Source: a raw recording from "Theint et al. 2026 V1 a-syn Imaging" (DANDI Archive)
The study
Lewy body dementias involve alpha-synuclein aggregates in cortical neurons and impaired visual perception. Thy1-jRGECO1a mice received alpha-synuclein pre-formed fibrils, which seed aggregates, or a control solution in primary visual cortex (V1), and were imaged awake through a cranial window over the following months, with or without visual stimuli.

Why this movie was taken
It is one of many recordings, not chosen for its content and possibly uneventful. It shows upper-layer V1 of an awake head-fixed mouse 5 months after injection; which injection is not stated, nor is the depth. Left: two-photon jRGECO1a fluorescence, brighter when neurons and their processes fire; it does not report aggregates. Right: same field, dF/F against each pixel's 30th percentile, 0% black to +60% white; faint flickering grain is photon noise. By protocol, gratings in one of 8 directions drift for 1 s, then 3 s of gray; onsets and directions are not in the file. 150 frames, 0 to 59.6 s, each averaging 4 raw frames (10 Hz), so fast events are blurred; excerpt of a longer recording, rigidly aligned and smoothed; depth motion remains and bleaching is uncorrected. Pixels 1.1 µm.

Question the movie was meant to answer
What activity, if any, do neurons and processes in this field show while gratings are presented, where and when?

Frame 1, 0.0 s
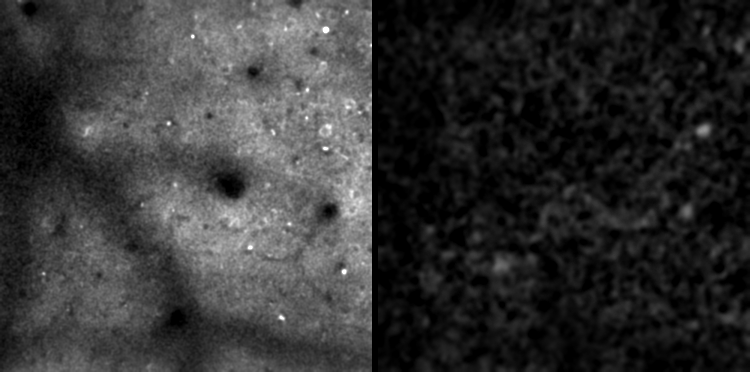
This is upper-layer visual cortex in an awake mouse. Most of the field is neuropil, a dense felt of dendrites and axons, with a few neuronal bodies showing as small rings because jRGECO1a is largely kept out of the nucleus. Blood vessels contain no indicator, so penetrating ones appear as dark holes, and the broad dark bands are probably shadows of vessels nearer the surface. The brightest compact dots may be indicator trapped in lysosomes, as known for jRGECO1a, or autofluorescent material, so their steady brightness is not evidence of firing.

When a neuron spikes, calcium enters through voltage-gated channels, binds the indicator and raises its fluorescence. In Thy1-jRGECO1a mice the signal then halves within about 0.1-0.2 s of the last response peak (PMC6181368), so it follows firing closely. In mouse V1, many neurons prefer particular grating directions, so each drifting grating should recruit a sparse subset. The recording asks which cells and processes respond here, months after injection.

At this moment the network is mostly quiet. One ring-shaped cell is about 26% above its baseline, consistent with recent spiking, and two weaker spots could be other cells or dendrites. A faint curved streak may be a dendrite carrying calcium. One frame cannot establish whether these signals are visually driven.

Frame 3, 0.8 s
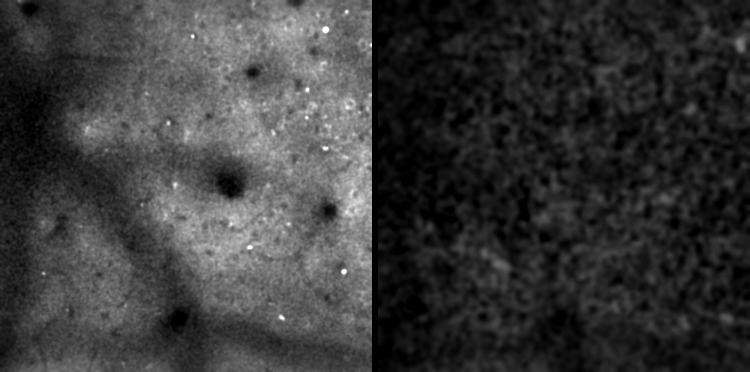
Activity in this patch of V1 stays sparse and weak, and no grating-like recruitment of many cells appears. The ring-shaped neuron that stood 26% above baseline is still about 17% up at 0.4 s and close to baseline by 0.8 s. A neighbour just beside it rises by about 30% at 0.4 s and has lost roughly half of that by 0.8 s. The curved streak is gone. Each neuron probably fired a short burst of spikes at a slightly different time, after which pumps and exchangers removed the calcium.

The first neuron's ring also fades from the fluorescence image, as it should when calcium falls, because resting jRGECO1a is dim. Vessel outlines and nearby compact dots hold their place and contrast, so a shift in depth is a less likely cause, though a small one cannot be excluded. The elongated glow beside the vessel shadow remains ambiguous, and a spot at the field's edge is too brief to interpret. The neuropil changes by only about 3%, so nothing yet points to a visual response.

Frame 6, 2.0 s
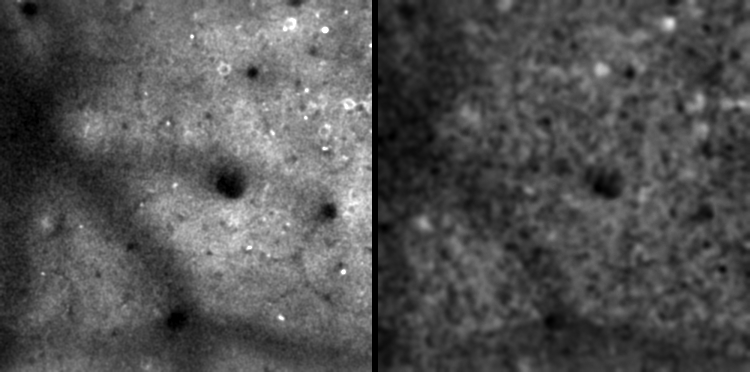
V1 shifts abruptly from sparse firing to field-wide activation. Single neurons flicker up while the neuropil stays quiet: one at 1.2 s, and at 1.6 s the ring-shaped cell that was active in the first frame. By 2.0 s the neuropil rises together by about 14% on both sides of the vessel shadows, and several scattered cell bodies rise by 30-40%, some now showing as clear rings. Calcium is probably entering many dendrites and axons at once as shared input arrives, with only a subset of neurons spiking strongly enough to stand out.

The brightest compact dots gain far less than the neuropil around them. That argues against a simple change in light or detector gain, which would scale everything, and supports the view that such dots do not report firing. The dark vessels are weaker evidence, because dim regions are damped in the dF/F view. Depth motion is an unlikely cause, since capillaries and dots look the same as rings appear.

A grating onset could drive this, but so could arousal or movement of the mouse; repetition at about 4 s intervals would favour the grating.

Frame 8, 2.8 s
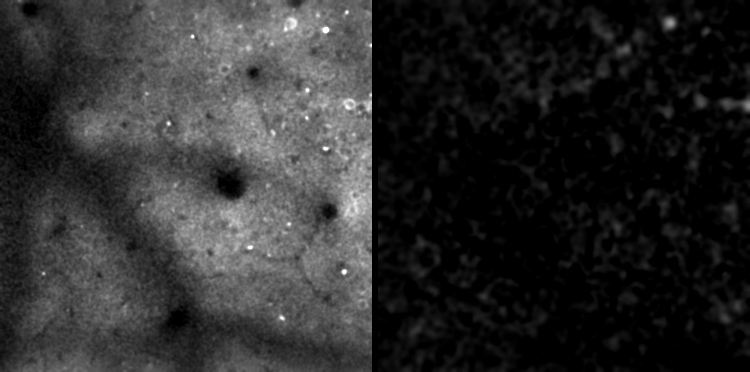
The shared activation of V1 is brief: neuropil calcium is still about 11% up at 2.4 s, then back at baseline by 2.8 s. As input subsides, pumps and exchangers probably clear calcium from the dendrites and axons. A few neurons outlast the neuropil. One cell body in the upper field is still 23% up at 2.8 s, as is an elongated signal at the field's edge, perhaps two cells or a soma with its process, suggesting stronger or later spiking there. Another spot beside the large penetrating vessel peaks only at 2.4 s and is nearly gone by 2.8 s, so the cells were not all active together.

So rapid a fall is normal for this indicator, whose signal halves within 0.1-0.2 s in Thy1-jRGECO1a neurons (PMC6181368), and it needs no tissue movement. A cell-like patch in the lower left dims beside a dark capillary profile that was there throughout. The neuropil is up for roughly 0.8 s, which a 1 s grating with its strongest drive near onset could produce; arousal remains possible.

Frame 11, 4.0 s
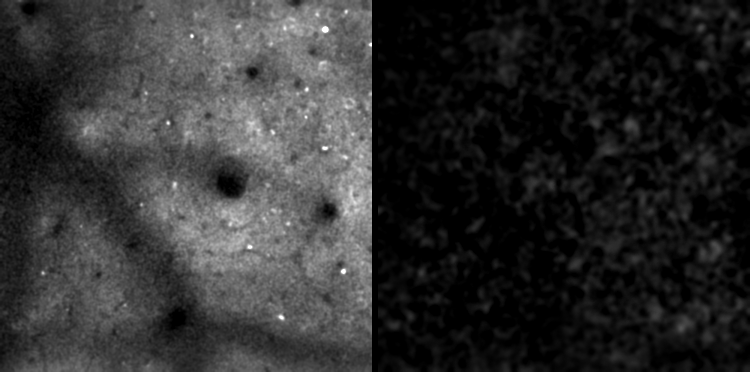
A second, weaker burst passes through this patch of V1 at 3.2 s, too soon after the 2.0 s event to be the next grating in a 4 s cycle. Neuropil calcium rises by only a few percent, mainly beyond the large penetrating vessel on the side of the smaller one, while several scattered neurons stand out by 15-25%. A ring-shaped cell near the field's edge is up again, a group beside the smaller vessel brightens, and an isolated cell in the lower left appears only for this frame. Probably a few neurons spiked on top of weaker shared input. The burst comes 1.2 s after the main rise began, which would suit a response to a 1 s grating switching off; a fluctuation in arousal could also produce it.

By 3.6 s nearly all of it has subsided, and at 4.0 s only a faint, diffuse signal remains. Falling calcium is enough to explain this, including the fading of rings in the fluorescence image, because compact dots and vessel outlines stay unchanged. The network is therefore probably quiet here rather than out of focus.

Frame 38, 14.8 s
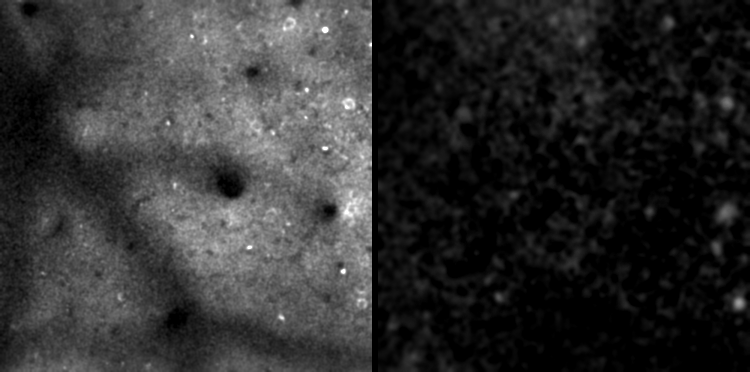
V1's shared activation recurs on a steady beat: neuropil calcium rises across most of the field at 6.0-6.4 s, 10.0 s and 14.0 s, by about 8-12%, each four seconds after the last and in step with the 2.0 s event. This strengthens the case for grating drive. One ring-shaped neuron on the vessel-free upper side of the field rises every time, by about 50% at 6.4 s, 57% at 10.0 s and 31% at 14.0 s, so it is a reliably responsive cell whose response varies in size. Another near it reaches 48% at 10.4 s but only about 25% in the neighbouring bursts. Rises at 4.8 and 9.2 s do not fit the beat, so ongoing activity or arousal contributes too.

By 14.8 s the neuropil has recovered, but several neurons, including a group beside the smaller vessel, remain raised; that group peaks at 14.4 s, after the neuropil, and one cell farther along the edge reaches 45% then. With an indicator this fast, slow clearance alone would hardly hold them up, so they probably kept spiking or spiked later. Capillaries and most dots do not change as these cells come and go, so depth motion is a weaker explanation.

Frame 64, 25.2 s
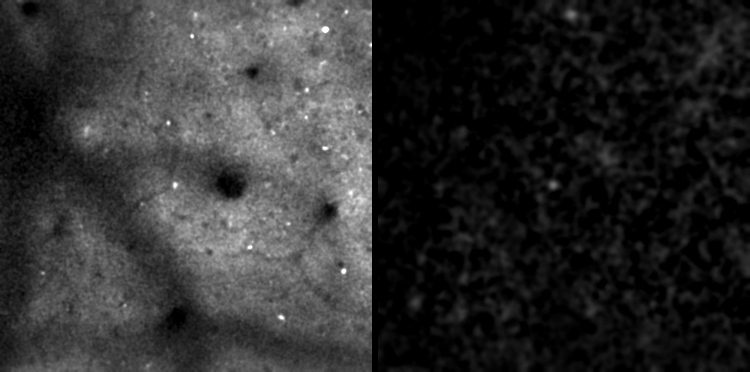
V1 gives two strong shared bursts here, at 18.0 s and 22.0 s, keeping the four-second beat. The 18.0 s burst is the largest so far: neuropil calcium rises by about 19% nearly everywhere. The cell at the field's edge that responded at 2.0 s responds again, by 34%, after staying weak in the three bursts between. At 22.0 s that cell is barely raised, while the strongest neuron reaches about 60%, is still 54% up at 22.8 s and fades to 24% by 23.2 s. Different cells thus dominate successive bursts, as changing grating directions could produce, though arousal is not excluded.

Somata also fire off the neuropil's schedule. The group beside the smaller vessel and two other cells rise together by about 25% at 19.2 s, 1.2 s after the burst began, and a lower-left cell reaches 37% at 21.2 s while the neuropil sits slightly below baseline.

By 25.2 s the neuropil is quiet and the rings have faded, as falling calcium predicts. One compact dot beside the large vessel has brightened by about a quarter and stays so, while most other dots change little; a small local focus change is possible, but it gives no reason to discount the silent neurons.

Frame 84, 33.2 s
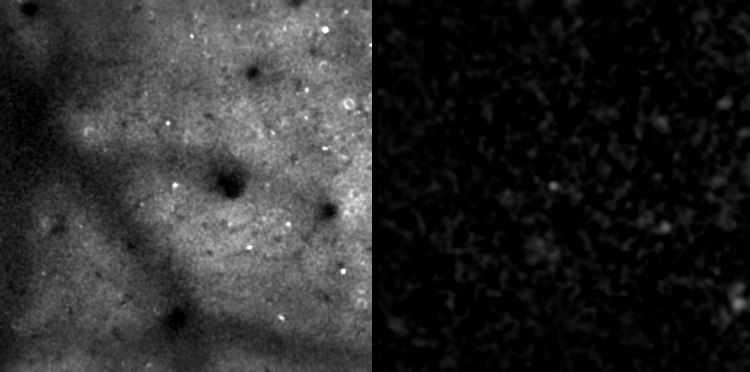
V1 keeps its four-second beat with shared bursts at 26.0 s and 30.0-30.4 s, and its neurons then peak in sequence. Neuropil calcium rises by about 10% and then 8%, the second burst being clearest in the upper-left and central field, and it has gone within about 0.8 s. The strongest neuron follows both bursts, reaching 36% and 45%. Another cell, between it and the large vessel, stands out only at 30.8 s, and a lower-left ring is up by about 30% from 30.8 to 31.6 s; the same ring also followed the 26.0 s burst, at 26.8-27.2 s. These cells probably spiked about a second after the shared input began, which could be a delayed response or one to the grating switching off.

A diffuse neuropil rise of about 8% at 32.4 s falls off the beat. With it the ring-shaped cell that was active in the first frame rises by 39%, so this is probably ongoing or arousal-linked activity.

At 31.6 s much of the side nearer the smaller vessel drops a few percent below baseline, which may be an intensity change or slight movement. By 33.2 s the neuropil is quiet, while one ring has reappeared that was missing at 25.2 s; its calcium is about 15% up, so it is probably active again rather than back in focus.

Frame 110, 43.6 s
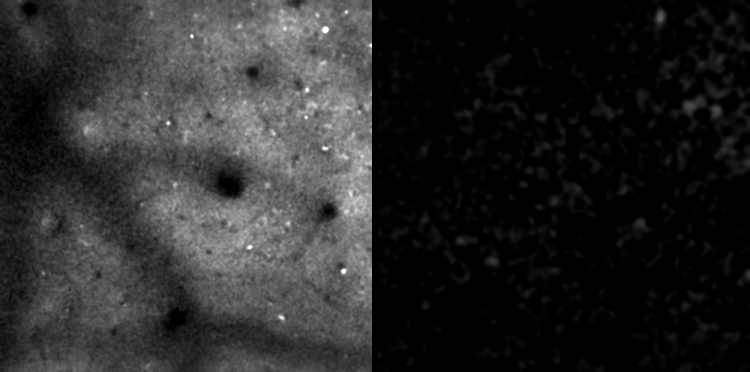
V1 fires three more shared bursts on the four-second beat, at 34.0-34.8, 38.0 and 42.0 s, with neuropil rises of about 10, 5 and 6%. At 34.0 s the cell at the field's edge responds strongly for the third time, four bursts after 18.0 s and eight after 2.0 s, as a neuron preferring one grating orientation would if directions came in a fixed order. An upper-field cell reaches 64% at 34.8 s, then rises alone by 37% near 37.2 s, between bursts.

The strongest neuron leads at 38.0 and 42.0 s, by about 40% each time, and at 42.0 s a thin streak below it is probably its dendrite; the streak is gone at 42.4 s while the soma stays bright, as faster clearance from a thin process would predict. Other cells come late: the group beside the smaller vessel is up 25-29% at 38.8-39.2 s and a lower-left ring 40% at 39.2 s, when the neuropil is already quiet.

The whole field dips by about 9% at 39.6 s and simply recovers at 40.0 s. A different lower-left cell flashes by about 40% at 43.2 s alone, 1.2 s after burst onset, and is mostly gone by 43.6 s. Such brief late events look more like spiking than refocusing, because vessels and most dots do not change with them.

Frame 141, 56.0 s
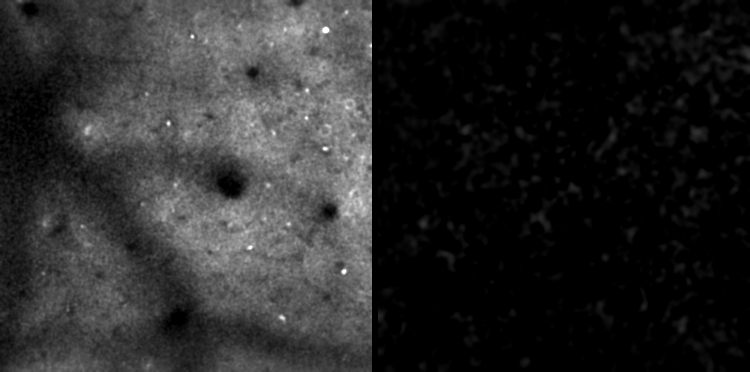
V1 keeps the beat with shared bursts at 46.0, 50.0 and 53.6-54.0 s, each raising neuropil calcium by about 11-12%, and each led by different neurons. A ring-shaped cell beside the strongest neuron peaks at 38% in the first. The cell at the field's edge dominates the second at 40%, its fourth strong response at every fourth burst (2.0, 18.0, 34.0, 50.0 s), which fits orientation preference with directions in a fixed order. The strongest neuron dominates the third: the neuropil is already up 9% at 53.6 s when that cell is only slightly raised, and it reaches 46% at 54.0 and 54.4 s as the neuropil falls. Probably shared synaptic input came first, then sustained spiking in a few cells.

Cells beside the smaller vessel climb later still, to 24% at 54.8 s, and an upper-field cell flashes by 39% at 47.2 s, 1.2 s after burst onset. These may be delayed or grating-offset responses. The patchy neuropil signal at 54.8-55.2 s is probably the tail of the same event.

At 47.6 and 52.4 s nearly the whole field dips 11-13% below baseline, evenly and without loss of sharpness, so an intensity or blood-volume change may contribute as well as reduced activity. By 56.0 s V1 is quiet, with some rings still visible, so falling calcium rather than lost focus explains the decline.

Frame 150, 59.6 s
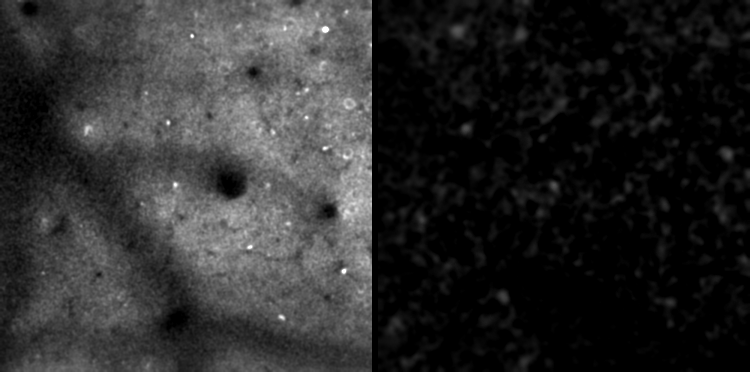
V1 ends the excerpt with one more shared burst, again outlasted by a few neurons. Neuropil calcium starts to rise by 57.6 s, mainly toward the cell-rich side of the field, and reaches about 8% at 58.4 s. The strongest neuron and its ring-shaped neighbour are up by only about 20%, and a cell just beyond them reaches 30% at 58.4 s. By 59.2 s the neuropil is quiet and the strongest neuron is back at baseline, yet its neighbour (16%) and the group beside the smaller vessel (24%) remain raised. That group again peaks about a second after the rise began, which suggests later spiking, perhaps at grating offset, more than slow calcium clearance.

The onset follows the 53.6 s rise by 4.0 s, one grating cycle, so visual drive remains the favoured explanation. The tissue shows no sideways jump here, so nothing in the image itself points to a body movement, although small movements or arousal evoked by the grating could still contribute.

By 59.6 s those neurons have dimmed, but their rings are still visible, which fits falling calcium. The dot beside the large vessel brightens again while most other dots barely change, so its cause is open.

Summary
Dendrites and axons in this patch of V1 receive shared input in brief bursts, and a few neurons spike strongly enough to stand out. There are fifteen bursts, one every 4.0 s: near 2, 6, 10, 14, 18, 22, 26, 30, 34, 38, 42, 46, 50, 54 and 58 s. Neuropil calcium rises by about 5-19% each time, most at 18.0 s, and is back near baseline within about 0.8-1.2 s. The strongest neuron responds in all fifteen, by roughly 20-60%, most at 6.4, 10.0, 22.0-22.4 and 54.0 s.

Some somata peak later than the neuropil. The group beside the smaller vessel is still about 10% up on average 1.2 s after burst onset, when the neuropil has recovered. The signal halves in 0.1-0.2 s in Thy1-jRGECO1a neurons (PMC6181368), so these cells probably keep firing or fire later. Between bursts V1 is mostly quiet, with weaker off-beat rises such as 4.8, 9.2 and 32.4 s.

Compact dots rise less than the neuropil around them, which argues against a light artefact. Capillaries and most dots do not change as rings come and go, so most of those changes are probably calcium; small depth shifts cannot be excluded. Whole-field dips at 39.6, 47.6 and 52.4 s have no clear cause.

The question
The movie answers this largely. Neuropil across most of the field, plus scattered neurons mainly on the cell-rich upper and right side, becomes active every 4.0 s, matching the grating cycle. Another recording of this mouse with gratings shows the same rhythm, while one in front of a black screen does not, so stimulus drive is very likely. In other mice, layer 2/3 neuropil responds to gratings more reliably than neighbouring cell bodies (PMC5519560). Onset times are not recorded, so taking each burst as grating onset is an inference, and movement or arousal evoked by each grating could contribute. Which direction was shown when, the injection type and any effect of aggregates cannot be read from this movie.

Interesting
1. The pattern of active cells repeats. Patterns eight bursts apart are more alike than chance (mean correlation about 0.34 across 40 sites, p < 0.001 by shuffling burst order), and four bursts apart weakly so (0.11-0.15, p ≤ 0.004), but well before the bursts they are not. The cell at the field's edge is strong only at 2, 18, 34 and 50 s, every fourth burst. If the eight directions ran in a fixed order, this would be direction tuning, with orientation tuning giving the four-burst repeat. My confidence is moderate, with under two full passes. The stimulus log would settle it.

2. Cells beside the smaller vessel and a lower-left ring often peak 0.8-1.2 s after burst onset (3.2, 19.2, 27.2, 39.2, 54.8 and 59.2 s). They could respond late or to the grating switching off. Confidence that they lag is moderate; the cause is open. Longer gratings and unaveraged frames would separate these.

3. A few cells fire off the beat: the ring active in the first frame rises again at 32.4 s, and an upper-field cell rises alone near 37 s. They may follow arousal or locomotion instead of gratings. Confidence is low. Pupil and running records, with volumetric imaging, would test it.

